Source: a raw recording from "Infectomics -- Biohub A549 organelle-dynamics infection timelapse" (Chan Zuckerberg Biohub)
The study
Live A549 human lung adenocarcinoma cells carrying fluorescent reporters are filmed on Mantis, a correlative label-free and light-sheet fluorescence microscope. With this marker there are three conditions, 81 fields each: uninfected (well B2), dengue virus at MOI 5 (well B3) and Zika virus at MOI 5 (well B4).

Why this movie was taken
It is one field of the dengue well, from a collection made to record cell and organelle dynamics during infection; it was not chosen for what it shows. Left panel: fluorescence, green = CAAX-mScarlet (plasma membrane), magenta = H2B-IFP (nucleus). Right panel: label-free phase of the same field, one plane. There are 11 frames, 120 min apart, from 5 h to 25 h after infection (taking the archive's 'hours post perturbation' as the first frame); 0.260 µm per pixel. Virus was added before filming. No channel reports which cells are infected. Fluorescence is a projection that may not span the full cell depth, shown with gamma 0.7 and fixed contrast; the brightest parts can saturate. Bleaching, drift and focus are uncorrected. Fields of one well can overlap, so they are not independent replicates. Cells can move far between frames.

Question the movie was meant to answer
What, if anything, changes in the shape, membrane, nuclei and number of cells over this period after exposure to dengue virus?

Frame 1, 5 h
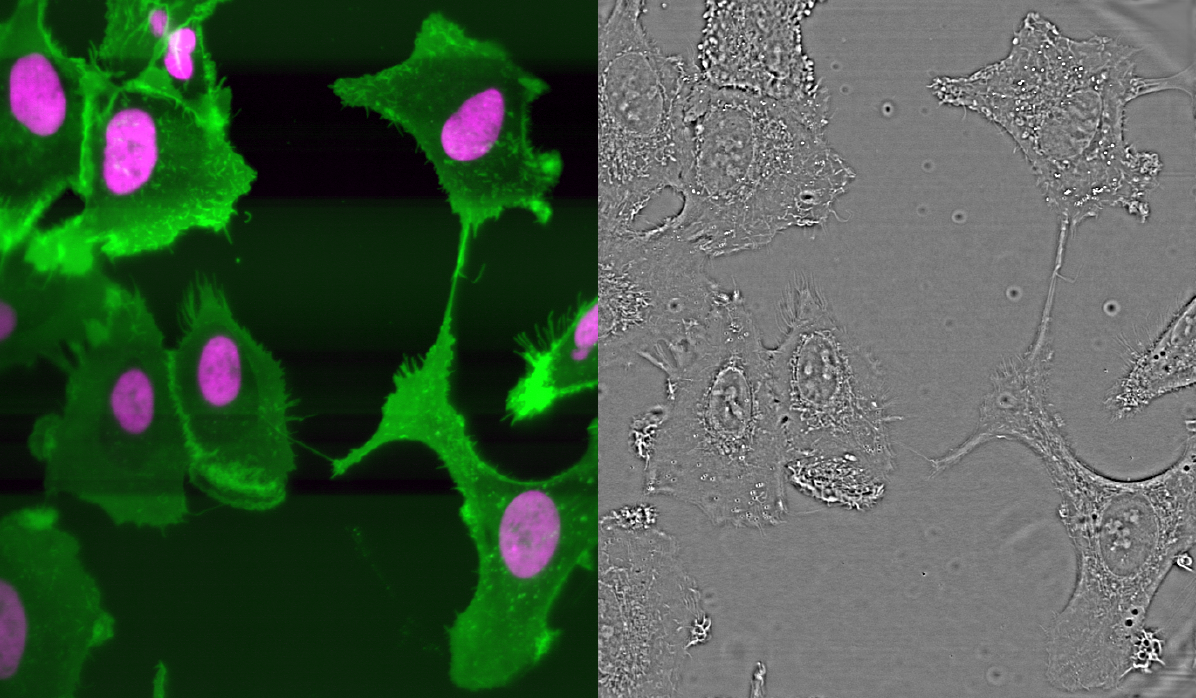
These A549 cells are lung-derived epithelial cancer cells on a flat substrate. Each spreads and crawls by pushing its membrane outward with actin and pulling its rear in with myosin. CAAX-mScarlet, lipid-anchored at the plasma membrane, traces edges, folds and protrusions; H2B-IFP marks chromatin, so it can report division or nuclear collapse. Dengue virus enters by endocytosis and replicates its RNA on remodelled ER membranes in the cytoplasm. The experiment asks whether this hidden work eventually alters cell shape, membrane, nuclei or number.

At 5 h, most cells look healthy: they are well spread, with smooth oval interphase nuclei, and phase shows nucleoli inside several of them. About ten cells lie wholly or partly in view, leaving ample room to move. Short microprotrusions cover the upper-left cell, and the neighbouring pair below carries fringes of fine spikes, either filopodia or retraction fibres, plus a folded ruffle at one end. A long, thin process spans the gap between the two cells farther right, probably a trailing tail or a stretched contact. One cell at the top already differs, with a compact, lobed, bright nucleus, a separate chromatin body and coarse granular cytoplasm, suggesting nuclear damage or early death. At 5 h, that is hard to attribute to dengue, and no channel shows who is infected.

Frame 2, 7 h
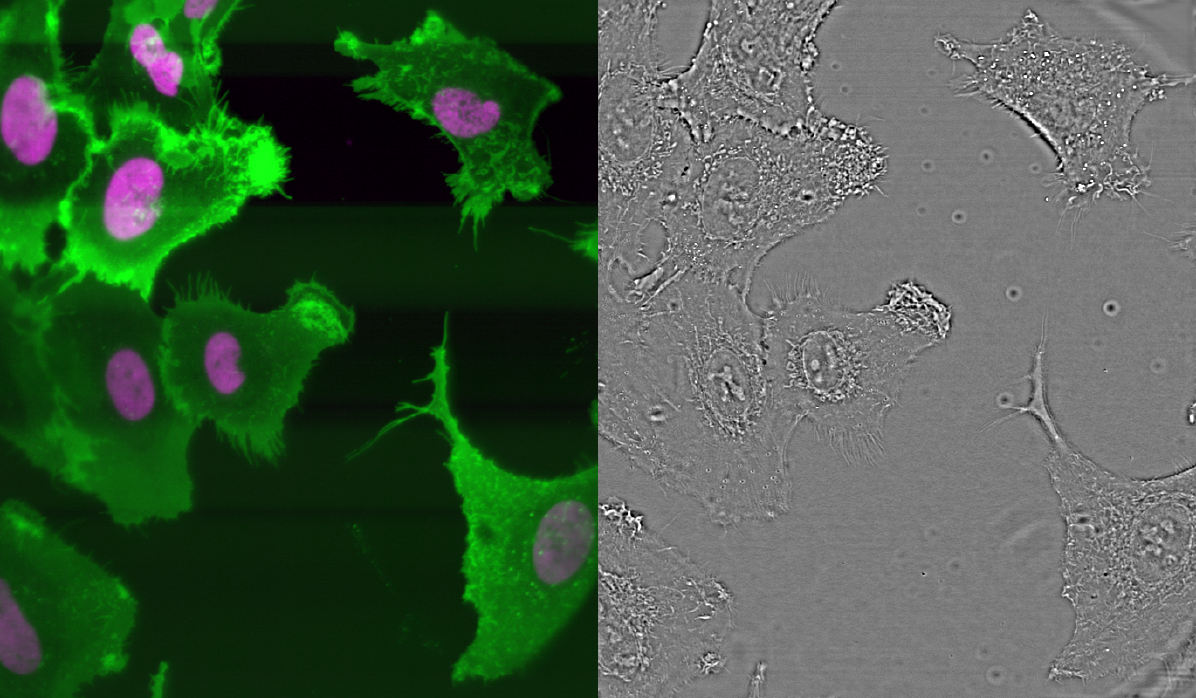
The cells are crawling and re-polarising, with no clear sign of virus damage. The right-hand cell of the neighbouring pair has switched its ruffle from its lower end to the opposite, upper end, where it now leads into open space. The spikes left along its lower margin are probably retraction fibres, still stuck to the substrate as that side pulls in. The upper-left cell has also gathered its membrane into a dense, folded front.

The long process between the two right-hand cells has parted. The lower cell has drawn in its broad arm, leaving a thin, branched remnant, as expected when myosin pulls on an extension whose adhesions are failing. The upper cell of these two has pulled in as well; its H2B has turned mottled, and phase no longer shows its nucleoli or nuclear outline, so it may be entering mitosis. The indented nucleus in the pair was perhaps squeezed by the cytoskeleton during turning.

My suggestion of early death in the top cell now looks doubtful: if it is the same cell, it has flattened, and its lobed nucleus is larger and less condensed. The cell at the right edge has mostly left view, so its absence is not a loss.

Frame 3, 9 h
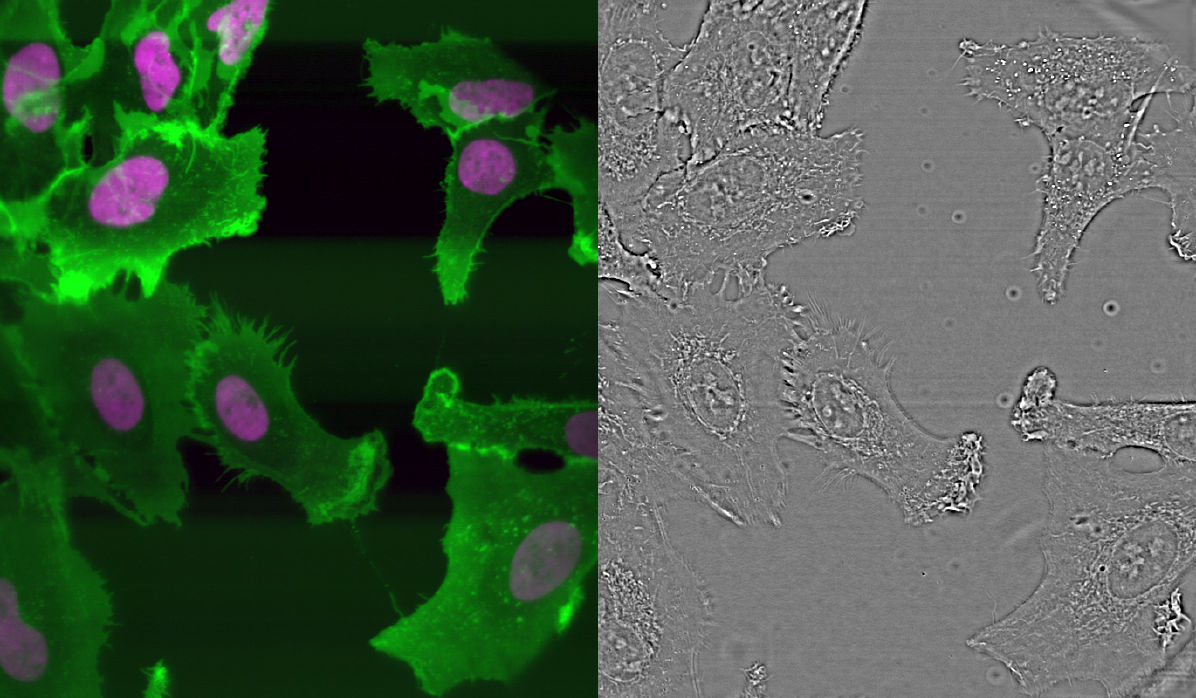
The cells are still migrating actively, with no visible sign of dengue damage. The right-hand cell of the pair has swung its ruffle from its upper to its lower end, its second reversal, so its polarity is short-lived. Long spikes now fringe the opposite margin, supporting retraction fibres there. Its nucleus has lost its notch and become oval, so that indentation was either mechanical and reversible or a part of the nucleus outside the imaged depth.

The upper-left cell's folded front has opened into a broad, flat lamella, as expected when stored membrane is spread over new actin. Creases now cross its nucleus, possibly from membrane or cytoskeleton pressing on it.

At the upper right, one cell has probably divided: two nucleated cells meet along a membrane border within roughly the footprint of one, and both carry the bright granules that cell had. At 7 h its chromatin was mottled and its nucleoli lost in phase; both nuclei now show nucleoli. They are as large as the earlier nucleus (about 190 to 200 µm² against 180), so they would have had to re-expand within two hours. No mitosis was caught, and arrival from the right edge is not excluded. Another cell has extended in below, so entry also raises the count. The top cell's elongated, intact nucleus further weakens my early-death suggestion.

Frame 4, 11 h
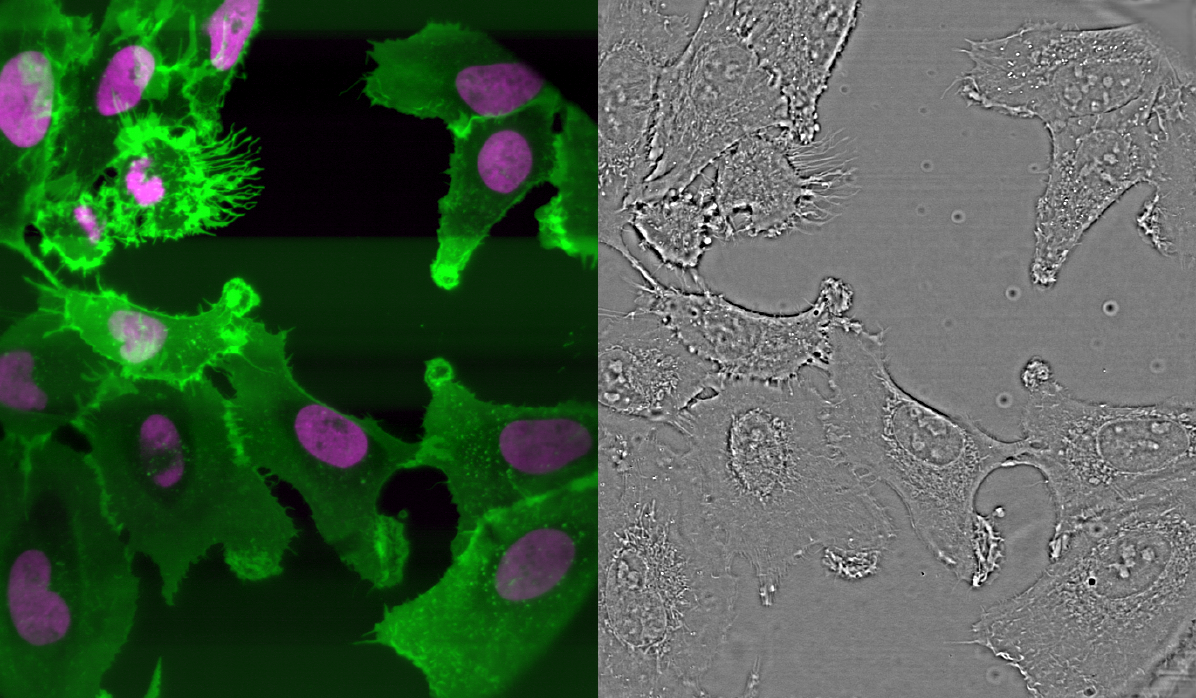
The most important change is a division. Where the upper-left cell had spread its lamella, two small cell bodies now sit side by side, each with compact, bright H2B chromatin, one horseshoe-shaped and one bar-like, as expected of sister chromatin masses near telophase. Long membrane fibres reach out to about the old lamellar edge, so they are probably retraction fibres left as the mother rounded up. Apoptosis would more likely give round chromatin beads and blebs. Rounding and segregation fell between frames, and the bodies look unequal. This cell's infection status is unknown.

Below them, a cell with a creased nucleus has moved in, probably from the left. Its similar creases leave some doubt about which cell divided.

The pair's right-hand cell has kept its ruffle at the lower end and now touches its neighbour on the right. Its partner's H2B signal looks pinched, with a dim middle, yet phase shows a whole oval nucleus, so I would not call this fragmentation.

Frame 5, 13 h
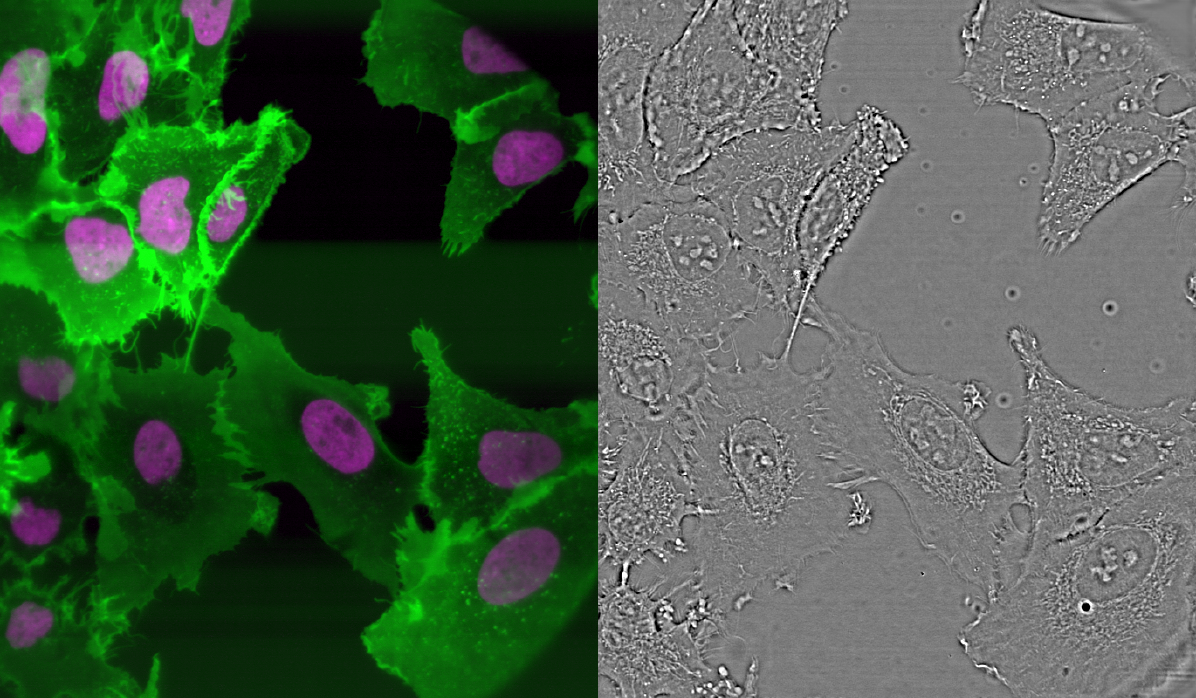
The division has finished: the compact chromatin at the upper left has given way to smooth, expanded interphase nuclei, and phase shows nucleoli again. Daughter cells normally decondense chromatin and respread by re-forming adhesions. Here the spike-fringed bodies have become flat cells, and the unequal sizes at 11 h have largely evened out. Three cells now share this spot. The left and middle ones are probably the daughters, with closely matched H2B signals; the narrow one is probably the creased-nucleus cell, which has left its place below and drags a thin tail back toward it. Its dimmer H2B fits, but the two-hour gap leaves these identities uncertain.

The partner cell's pinched nucleus is a complete oval again, so it was not fragmenting.

At the lower left, another cell has probably divided. One large bean-shaped nucleus (about 280 µm²) has been replaced by two small, equally bright, lumpy nuclei (about 110 to 120 µm² each), in two contracted cells fringed by membrane fibres and folds, as expected of daughters just respreading. Mitosis was not caught, and entry from the edge remains possible. No nucleus in view has clearly collapsed, so I see no dengue-related death.

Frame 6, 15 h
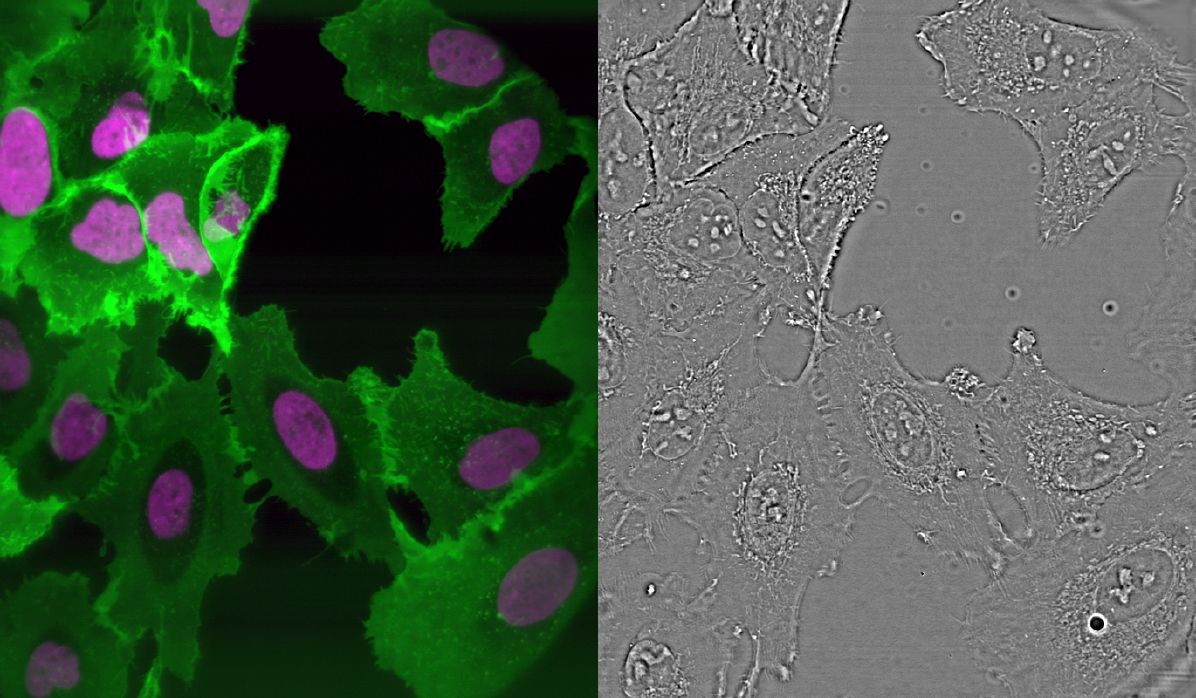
The two probable daughters have settled back into the sheet, and their membranes now meet along a smooth, continuous border that looks like a maturing cell-cell contact. Crowding probably shapes their nuclei, since one is notched and the other has lengthened beside the narrow cell.

That narrow cell has drawn in most of its trailing tail and lost the tall ruffle at its upper tip. Its nucleus is now smaller in outline and irregular, with membrane folds and a patch of membrane signal across it. Compression or overlap with its neighbour seems likelier than death, because its chromatin is dim rather than condensed and the cell has no blebs, but it is the one to watch.

Elsewhere, a large creased nucleus at the left edge has become smooth and oval, so those creases were also reversible. The folded cells at the lower left have flattened, and the lower cells now abut more closely. I count about 15 nuclei in both frames, so there is no net gain or loss and no clear dengue effect.

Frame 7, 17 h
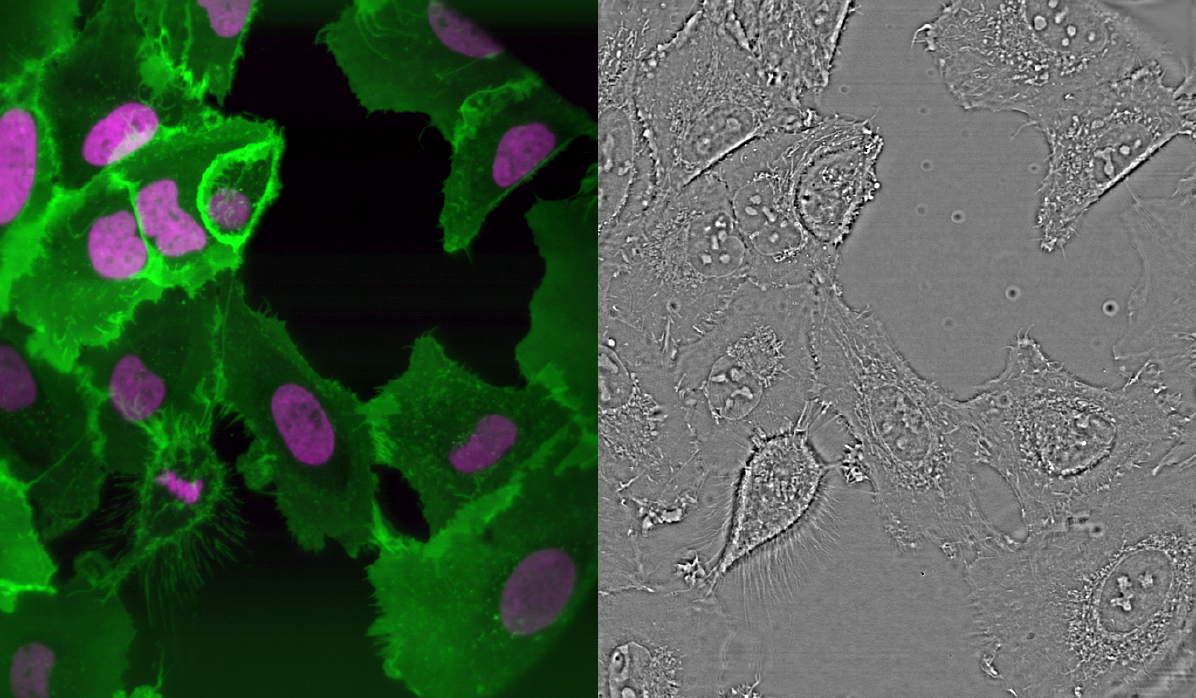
Another cell is caught in mitosis: the lower-central cell, flat with an oval nucleus at 15 h, has condensed its chromatin into one ragged H2B bar, while phase no longer shows its nucleoli or nuclear outline. This is probably a metaphase plate, or late prometaphase, since some chromosomes look out of line. Its body has contracted into a thick teardrop, ringed by membrane fibres reaching over its former footprint. Known mitotic rounding weakens adhesions and raises cortical tension, leaving such fibres anchored. The same pattern here, around an undivided plate, supports my 11 h reading.

As it withdrew, the left neighbour moved its nucleus and cytoplasm into the space above, and the gap there closed.

The narrow cell has drawn in its lower tail and rounded within a bright membrane rim. Its nucleus is rounder, still dim and not fragmented, so early mitotic rounding or partial detachment is possible; death is not established.

About 15 nuclei remain. Cells in the dengue well can still enter mitosis, though this cell's infection status is unknown.

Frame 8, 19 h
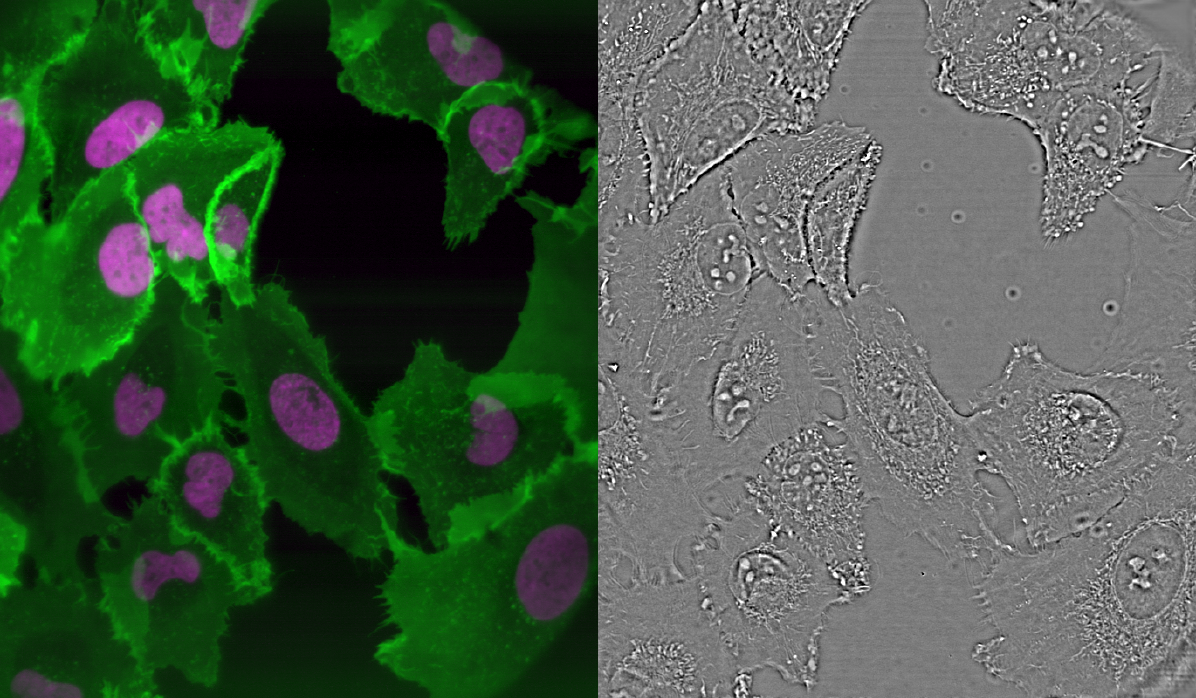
The division caught at 17 h has succeeded. Where one cell held a metaphase-like plate, two cells now lie along its former teardrop axis, roughly across the plate, as expected if the spindle pulled the sister chromatids that way. Anaphase and cytokinesis fell between frames. Both daughters have decondensed their H2B chromatin and flattened over much of the fibre-fringed footprint, probably re-forming adhesions where the retraction fibres had stayed anchored. Their nuclei are lobed, which may reflect recent reassembly or squeezing during respreading; neither has fragmented.

The narrow cell has flattened into a wedge with an intact, dim nucleus, so my suggestion of early mitotic rounding now looks wrong. Beside it, the middle probable daughter's nucleus has become deeply lobed, while the left one has smoothed out and its cell has spread a broad lamella.

I count about 16 nuclei, up from 15, matching this division. Exposure to dengue has not stopped this cell from completing mitosis, but its infection status is unknown.

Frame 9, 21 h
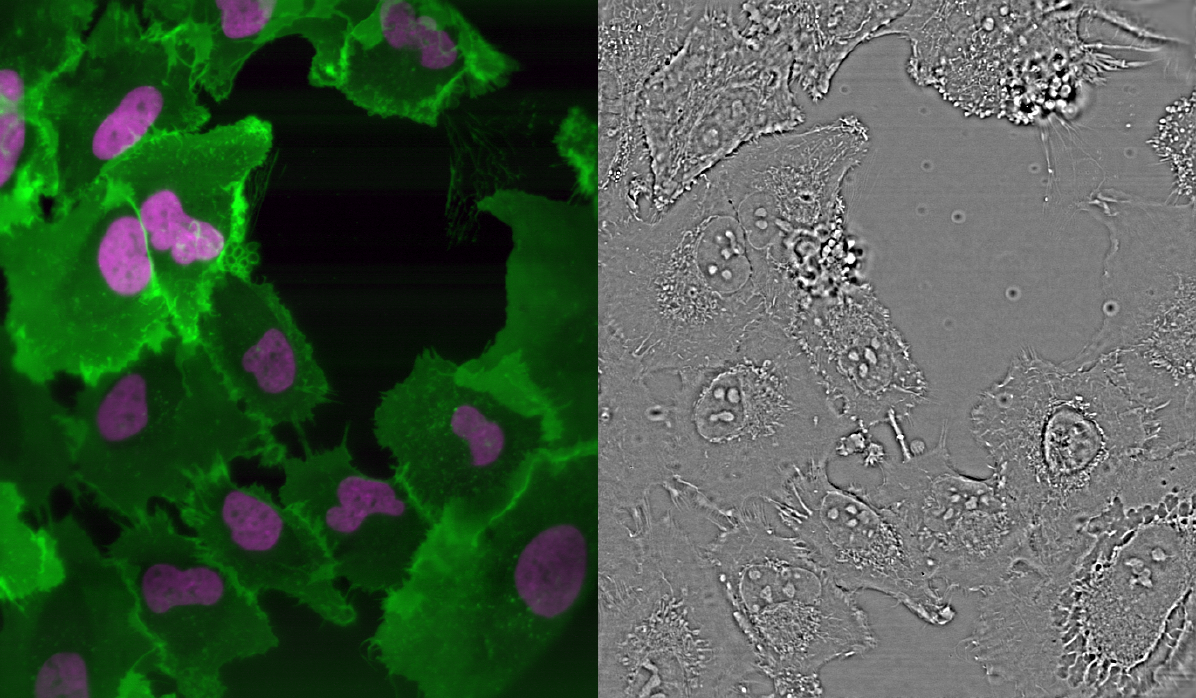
Two cells have pulled off the substrate and are blebbing, the strongest sign of injury so far. The narrow cell has lost its wedge and left fine fibres along its old outer edge. A cluster of empty membrane bubbles, granular in phase, marks its lower end, so cortical contraction has probably forced membrane off the cytoskeleton. At the upper right, the lower cell has withdrawn from its fibre-marked footprint, and phase shows a similar cluster there. Early apoptosis is plausible, making my 15 h preference for compression or overlap less secure.

No chromatin beads are visible, but neither cell's own nucleus can be recognised in H2B. The lobed nucleus beside the narrow cell's bubbles is uniformly as bright as the middle daughter's, and the one at the upper right looks like the top cell's single lobed nucleus. The missing chromatin has probably risen above the imaged depth as the cells lifted. Dengue could contribute, but infection status is unknown.

Meanwhile, the large central cell has probably divided: two smaller nuclei, one notched and one lobed, now lie along its former long axis in separate, spread cells. At 19 h its phase image lacked distinct nucleoli and its H2B was mottled, consistent with approaching mitosis, although mitosis itself was not caught.

